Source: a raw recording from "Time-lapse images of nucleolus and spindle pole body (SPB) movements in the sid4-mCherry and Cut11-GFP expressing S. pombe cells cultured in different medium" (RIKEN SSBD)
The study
Cells were grown in five media (YEA with 3% glucose, taken as the reference; YEA with 0.04% glucose; YEA with 3% glucose and NH4Cl; EMM; EMMG) and imaged to ask how nutrients affect movements in the nucleus. Each medium was imaged on a single day.

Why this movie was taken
It is one of several fields of cells in EMM minimal medium (standard recipe: ammonium as nitrogen source), not chosen for any event. Single panel. Green: Cut11-GFP, nuclear envelope. Magenta, taken about 5 s after green: a red marker listed as Sid4-mCherry (spindle pole body) but about 1 µm wide and in a dataset named "nucleolus"; it is probably nucleolar (inference), so its identity is unsure. Overlap is white; cell bodies are faint background. Spinning-disk maximum projections of 41 planes 0.2 µm apart, lightly smoothed, so envelopes may look like mottled discs and depth is lost. 57 frames, 30 s apart, 2.0 to 30.0 min after acquisition began; 0.16 µm per pixel. Nine black frames are missing files. Contrast is fixed; bleaching and drift are uncorrected. No stimulus is recorded; temperature and time in medium are unknown.

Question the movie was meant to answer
How, if at all, do the nuclear envelope and the red-marked body change in position or shape over about half an hour in EMM?

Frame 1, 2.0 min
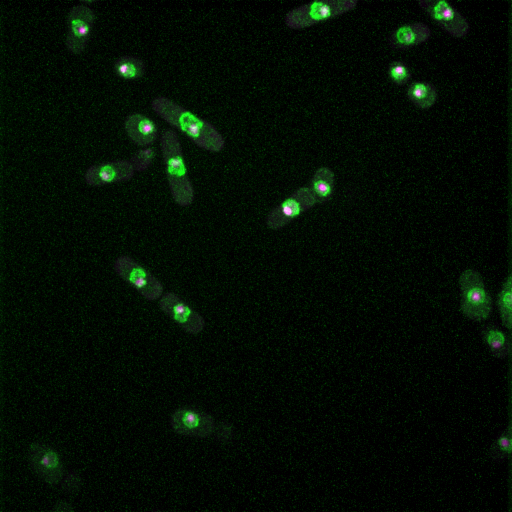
These are fission yeast cells, each with one nucleus bounded by an envelope studded with pore complexes. Cut11-GFP marks that envelope because Cut11 is a membrane-spanning nucleoporin, which in mitosis also helps anchor the spindle pole body. In other work, several interphase microtubule bundles attached to the envelope push on the nucleus as they grow, keep it central and deform its envelope [PMC8015250], while the nucleolus usually lies opposite the spindle pole body. Mitosis is closed: the envelope elongates and splits without general breakdown, opening only locally [PMC11148042]. The movie asks how far the envelope and the red-marked body move or deform over half an hour in EMM.

Most cells now look to be in interphase: each clear nucleus is a single compact envelope with one broad red-marked body, usually toward one side, and none is stretched or dumbbell-shaped. The two longest cells near the centre have central nuclei, and the larger is elongated and indented, perhaps from late G2 growth or from forces on the envelope. Below them, two end-to-end cells, probably recent sisters, carry the body on the nuclear sides facing each other. Nucleoli trailing behind leading spindle poles would leave this arrangement. The end-to-end pair to the right lacks it: there one body is central and the other lies away from its neighbour, so position says little about the marker's identity. Very short, round profiles are probably cells tilted on end.

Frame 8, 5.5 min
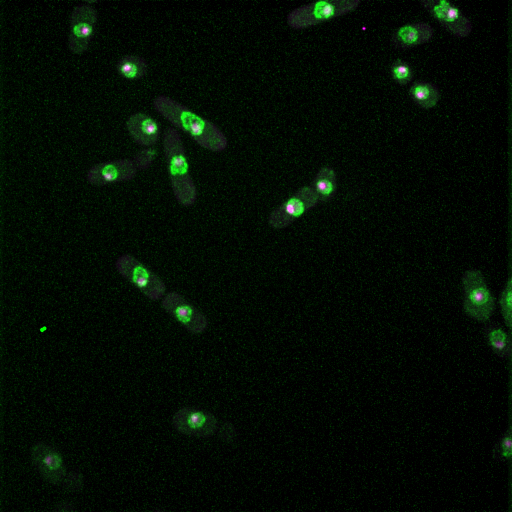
The nuclei are being flexed in place, while the cells stay in interphase: no envelope stretches into a dumbbell and no nucleus leaves its part of the cell, apart from a small drift shared by the whole field. In the longest cell, the indented envelope changes outline between frames and is a smoother oval by 5.5 min. Its indentation therefore looks like a transient deformation rather than a fixed shape. The upper of the two probable sisters goes from lobed to a more elongated nucleus, while the lower one becomes rounder.

Brief pushes by growing microtubules, passed through their attachments to the envelope, are a likely cause. Chromatin motion or nuclear rotation seen in projection could contribute. The red-marked body mostly keeps its side of each nucleus, as a large nucleolus would. In the lower sister it now projects nearer the nuclear centre, so the facing-sides arrangement is less clear and supports nucleolar identity only weakly.

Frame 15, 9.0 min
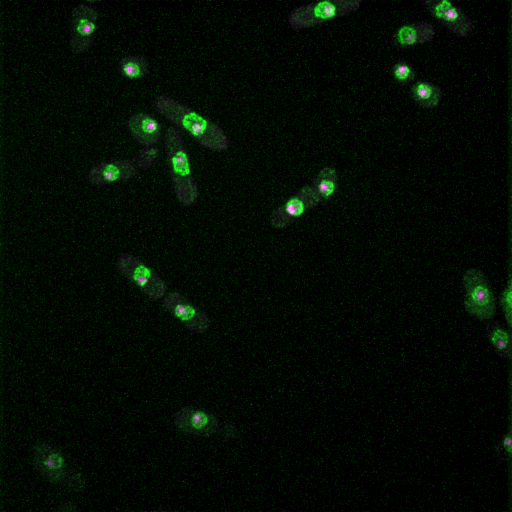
The interphase nuclei keep changing shape on a scale of minutes, and the deformations reverse. In the probable sisters the two shapes swap: the upper envelope shortens and rounds up, while the lower one flattens and lengthens by 9.0 min. In the shorter of the two central cells, a notched, compact nucleus becomes narrower and angular along the cell axis, mostly after 7.0 min. The longest cell's nucleus is irregular again around 7.0 min, then broader.

Changes this quick, differing between neighbours, fit local, intermittent forces, probably from microtubules on a pliable envelope, better than growth. Nuclear rotation could contribute in projection. The central nucleus's stretch alone does not indicate anaphase: it has no waist and still holds one red-marked body.

In the lower sister that body again lies toward its sibling, so its central position at 5.5 min was temporary, perhaps a nuclear tilt. Elsewhere the body largely keeps its side, and the round nucleus in the pair to the right barely deforms.

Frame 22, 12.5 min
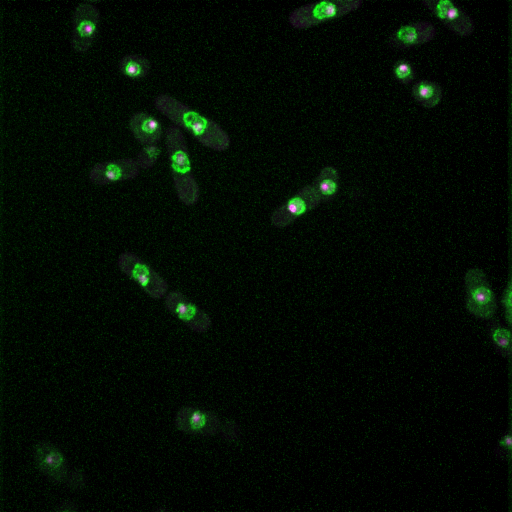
The longer cells' nuclei keep being flexed without travelling through their cells, and the dents recur. The longest cell's envelope is drawn out and irregular at 11.0 min, smoother at 11.5 min, and two-lobed by 12.5 min, with the red-marked body in one lobe. This is probably not anaphase: the nucleus has hardly lengthened, the lobes stay broadly joined, and the body is still single. The other central nucleus becomes notched within 30 s, then fuller and broader, so its earlier stretch only partly relaxes. It stays about 4 µm long, against 3.6 µm at 5.5 min, and its single red-marked body, round at 9.0 min, is slightly drawn out, to about 1.8 by 1.2 µm. This could be an early change before mitosis or simple flexing.

The upper probable sister lengthens again, reversing its 9.0 min shape, while the lower stays about as long and gains a notch. Intermittent microtubule pushing on a pliable envelope remains the likely cause, with rotation contributing to the projected outlines. Each body largely follows its own side of the nucleus, whereas the pair to the right stays nearly round, so the deformation is cell-specific. A faint Cut11 patch beside the left-hand cells becomes clearer, perhaps a nucleus shifting into the imaged depth.

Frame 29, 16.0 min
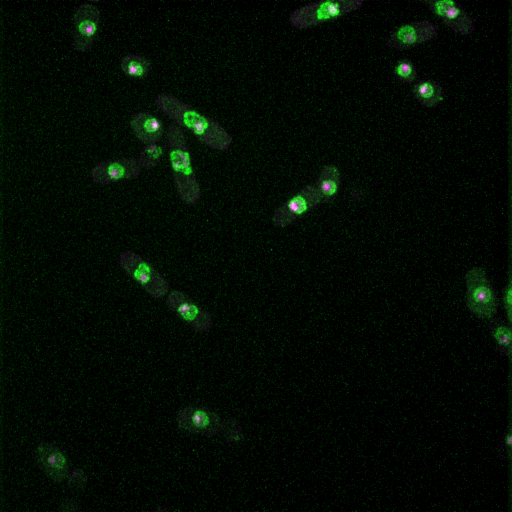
The shorter central cell is probably entering mitosis, because its red-marked body is being pulled apart inside an undivided nucleus. The body is drawn out along the cell axis from 13.0 min, lies in two separate pieces by 14.5 min, and forms an irregular strand beside a smaller piece at 15.5–16.0 min. Meanwhile the nucleus enlarges in projection from about 9.7 to 11.3 µm². Its envelope, a fairly smooth oval through 13.5 min, is notched by 14.5 min and carries a corner toward one cell end from 15.5 min. Condensing, separating nucleolar chromatin and an early spindle pressing on the envelope would explain these changes together; a push from outside would not readily divide the body. The spindle itself is unlabelled. The nucleus has gained only about 0.6 µm in 3.5 min, so it is not elongating at anaphase B speed, which reaches about 1.1–1.2 µm per minute in other work [PMC6391065].

The longest cell's nucleus mostly stays indented, with one compact red-marked body in the same lobe and no lengthening, so it still looks interphase.

In the lower sister, the body juts toward its sibling at 13.0 min, is drawn in as the nucleus rounds up, then returns to that side. The nucleus may deform or tilt there. The faint Cut11 patch has clearer red signal beside it, supporting a nucleus partly outside the imaged depth.

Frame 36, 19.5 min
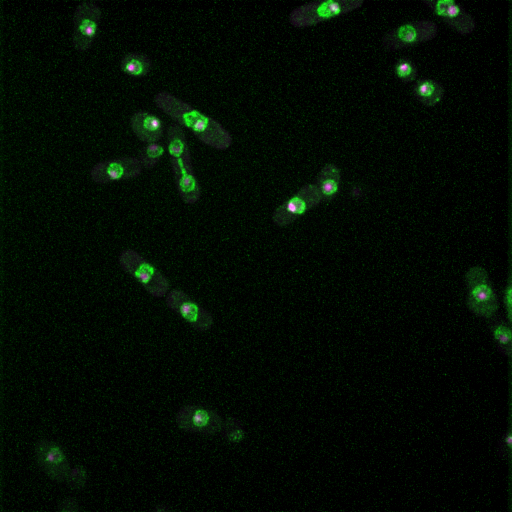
The shorter central cell is in anaphase B of closed mitosis, its nucleus splitting while the envelope stays largely intact. The nucleus has lengthened to about 5.6 µm along the cell axis by 16.5 min, with its red-marked body a branched strand, and by 18.0 min it is a dumbbell of two small round nuclei joined by a short bridge; the transition fell within the missing frames. Their separation then grows from about 3.9 to 6.0 µm by 19.5 min as the Cut11-bearing bridge lengthens and thins, almost certainly driven by a spindle elongating inside it. The bridge's signal fades near the upper daughter, but severing cannot be judged.

Each daughter has inherited one compact red-marked body about 1 µm across. It lies about 0.3 µm behind the daughter's centre, on the bridge side, rather than as a sharp dot at the leading pole. That argues against a spindle pole marker and fits nucleolar material that was divided and trails the poles. Each body is dimmer than the parent's, as expected if the material was shared out.

The longest cell's nucleus stays indented and undivided, with a compact body. Beside the left-hand cells, the faint patch becomes a ring containing red signal, confirming a nucleus.

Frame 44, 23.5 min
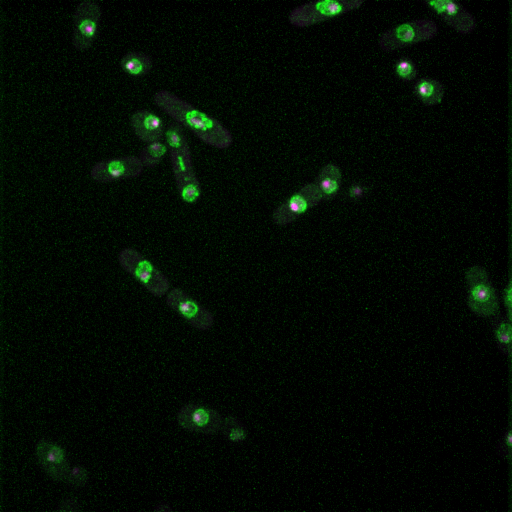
The dividing cell is in late anaphase B, and its spindle is probably still elongating: the daughter nuclei separate by about another half, from 6.0 to 9.0 µm, and approach the cell ends. They move apart at about 1.1 µm per minute until 21.0 min and at about 0.6 µm per minute after that, perhaps as the spindle finishes elongating or the nuclei near the cell ends.

Cut11 has partitioned along the bridge. From 20.0 min it forms a bar in the middle, about 3 µm long, with weak or absent signal toward each daughter, and the bar persists at 23.5 min. In other work, specialized pore complexes at the bridge midregion are dismantled late in anaphase, and this opens the envelope locally there [PMC11148042]. The gaps are therefore probably pore-poor membrane rather than cuts, and the remaining bar suggests midzone pore removal is unfinished.

Each daughter keeps a compact red-marked body. In the longest cell, the body stays about 1.5–1.7 µm long through 22.5 min and is a 2.4 µm strand along the cell axis at 23.5 min, while the envelope narrows, beads and lengthens slightly. The neighbour's body was drawn out in the same way before its nucleus split, so early mitosis is now the likelier reading, though flexing is not excluded and there is no dumbbell.

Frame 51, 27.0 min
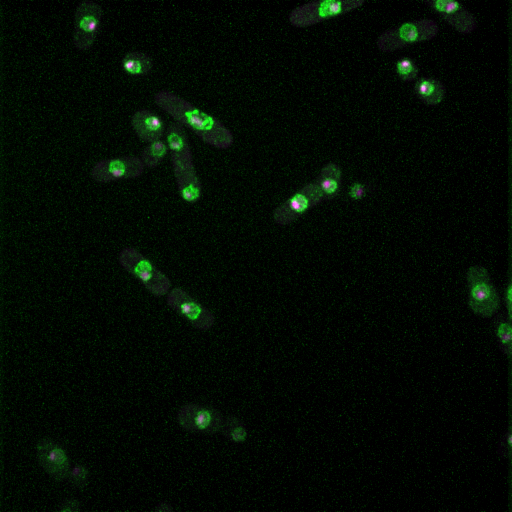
The dividing nucleus is completing its separation. The Cut11 bar at the bridge midzone shortens and breaks up between 25.0 and 25.5 min, leaves only faint spots by 26.0 min and is barely detectable 30 s later. The daughters stay bright, so this is local loss rather than bleaching, and fits the pore removal and local envelope opening known from other work. Cut11 cannot show when the membrane itself was cut.

The daughters reach their greatest separation, about 9.5 µm, at 25.0 min, then come back by about a tenth by 27.0 min, mostly through the upper one moving inward. The recoil starts as the bar breaks up. In other work, midzone pore removal opens the envelope, and that opening triggers spindle disassembly [PMC11148042]; the spindle has therefore probably stopped pushing and come apart, releasing the nuclei. A small Cut11-bearing point on the lower daughter, facing the former bridge, is probably a stalk remnant being absorbed.

The longest cell's envelope becomes angular but keeps the length it gained, about 5.0–5.2 µm, and its red-marked body stays drawn out, mostly 2.0–2.3 µm. The change seen at 23.5 min has therefore lasted, which favours early mitosis over a passing dent, but anaphase elongation has not begun.

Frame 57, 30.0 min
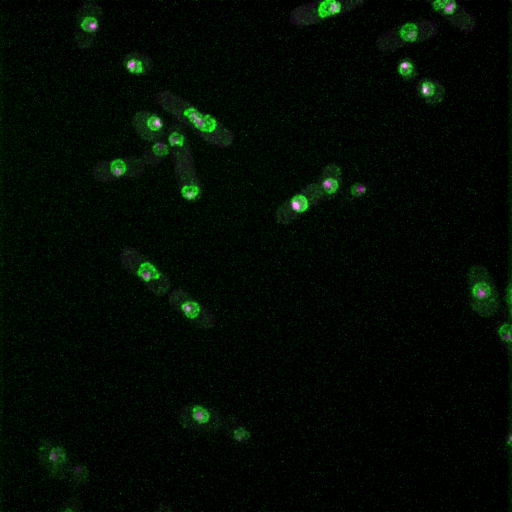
The two daughter nuclei are settling after division. Their separation stays near 8.5 µm, so the inward recoil has ended and no spindle force appears to be moving them. The upper daughter becomes slightly rounder, and the lower one's Cut11-bearing point is lost by about 29.5 min, supporting the idea of a stalk remnant being absorbed. Each still holds one compact red-marked body; cytokinesis cannot be judged.

The longest cell is probably in mitosis and beginning to elongate its nucleus. The envelope bulges toward one cell end around 28.5 min and lengthens from about 5.2 to 6.3 µm by 30.0 min, well beyond the 5.3 µm reached in its earlier reversible flexing. Its red-marked body is briefly compact at 28.0–29.0 min, then a 2.8 µm strand along the cell axis at 30.0 min. The neighbouring cell passed through a similar stage shortly before its dumbbell, but here the movie ends without one, so anaphase is not shown.

The upper probable sister grows a corner toward its sibling while the lower one rounds up. Over this half hour in EMM, the interphase nuclei that deformed did so in place, many others stayed nearly round, and the red-marked bodies mostly kept their sides; large displacement came only with mitosis.

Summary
Each fission yeast nucleus is enclosed by a pliable, Cut11-marked envelope. In interphase, microtubules probably flex it while keeping it positioned, and the compact red-marked body, probably the nucleolus, usually stays toward one side. Several nuclei, chiefly those of the longer cells and the probable sisters, changed outline within minutes, often reversibly, without travelling through their cells; many others stayed nearly round. The shorter central cell then underwent closed mitosis. Its red-marked body was drawn out from 13.0 min and in two pieces by 14.5 min, while the nucleus enlarged. The envelope was cornered from 15.5 min, probably by an early spindle, longer at 16.5 min and a dumbbell by 18.0 min. The daughter nuclei moved from 3.9 to 9.5 µm apart by 25.0 min, almost certainly driven by spindle elongation. A Cut11 bar stood mid-bridge from 20.0 min, broke up from 25.0 min and was almost gone by 26.5 min, consistent with local pore removal and envelope opening. The daughters recoiled by about a tenth, then settled. In the longest cell the body stretched at 23.5 min and the nucleus reached 6.3 µm by 30.0 min, so this cell is probably in mitosis too, but it had not divided.

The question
The movie answers this partly. Interphase envelopes that deform do so in place: the probable sisters swap shapes between 5.5 and 9.0 min, and the longest cell's nucleus is indented at 2.0 and 16.0 min but broader at 9.0 min. The red-marked body largely keeps its side and stays compact in interphase, with temporary shifts such as the lower sister's at 5.5 min. It changes shape strongly in the dividing cell, where it elongates, fragments and is shared out as one compact body per daughter, about 1 µm across. Large displacement also comes with division. Missing frames hide the onset of splitting, the spindle is unlabelled, projection confuses rotation with deformation, and the red marker's identity is unsure. A few faint nuclei that appear beside other cells probably drift into the imaged depth. One field of one medium cannot show an effect of EMM.

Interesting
1. Deformability differs between cells: the longest cell's nucleus is repeatedly dented, while those in the right-hand pair stay nearly round. Cell-cycle stage, envelope excess or microtubule force could explain this. The difference is clear, but its cause is uncertain, and the longest cell's late changes are probably mitotic. Image tubulin with Cut11 in 3D, measure shape against cell length, and depolymerize microtubules.

2. The red-marked body comes apart before the nucleus does: it is in two pieces by 14.5 min, at least 2 min before the nucleus is clearly elongating and 3.5 min before the dumbbell is seen. In a rich-medium field of the same dataset the body also stretches before the dumbbell forms. Chromatin condensation and early spindle forces could both divide nucleolar material. I am fairly sure of the order in this cell but not of the cause, and the marker is unverified. Image a known nucleolar protein with tubulin, and test condensin mutants.

3. The daughters' inward recoil begins as the Cut11 bar breaks up. In other work, midzone pore removal opens the envelope and triggers spindle disassembly [PMC11148042], which would release tension; remaining membrane may also pull. The recoil is seen in only one cell and the mechanism is a guess. Image tubulin and a luminal membrane marker, and cut spindles by laser.

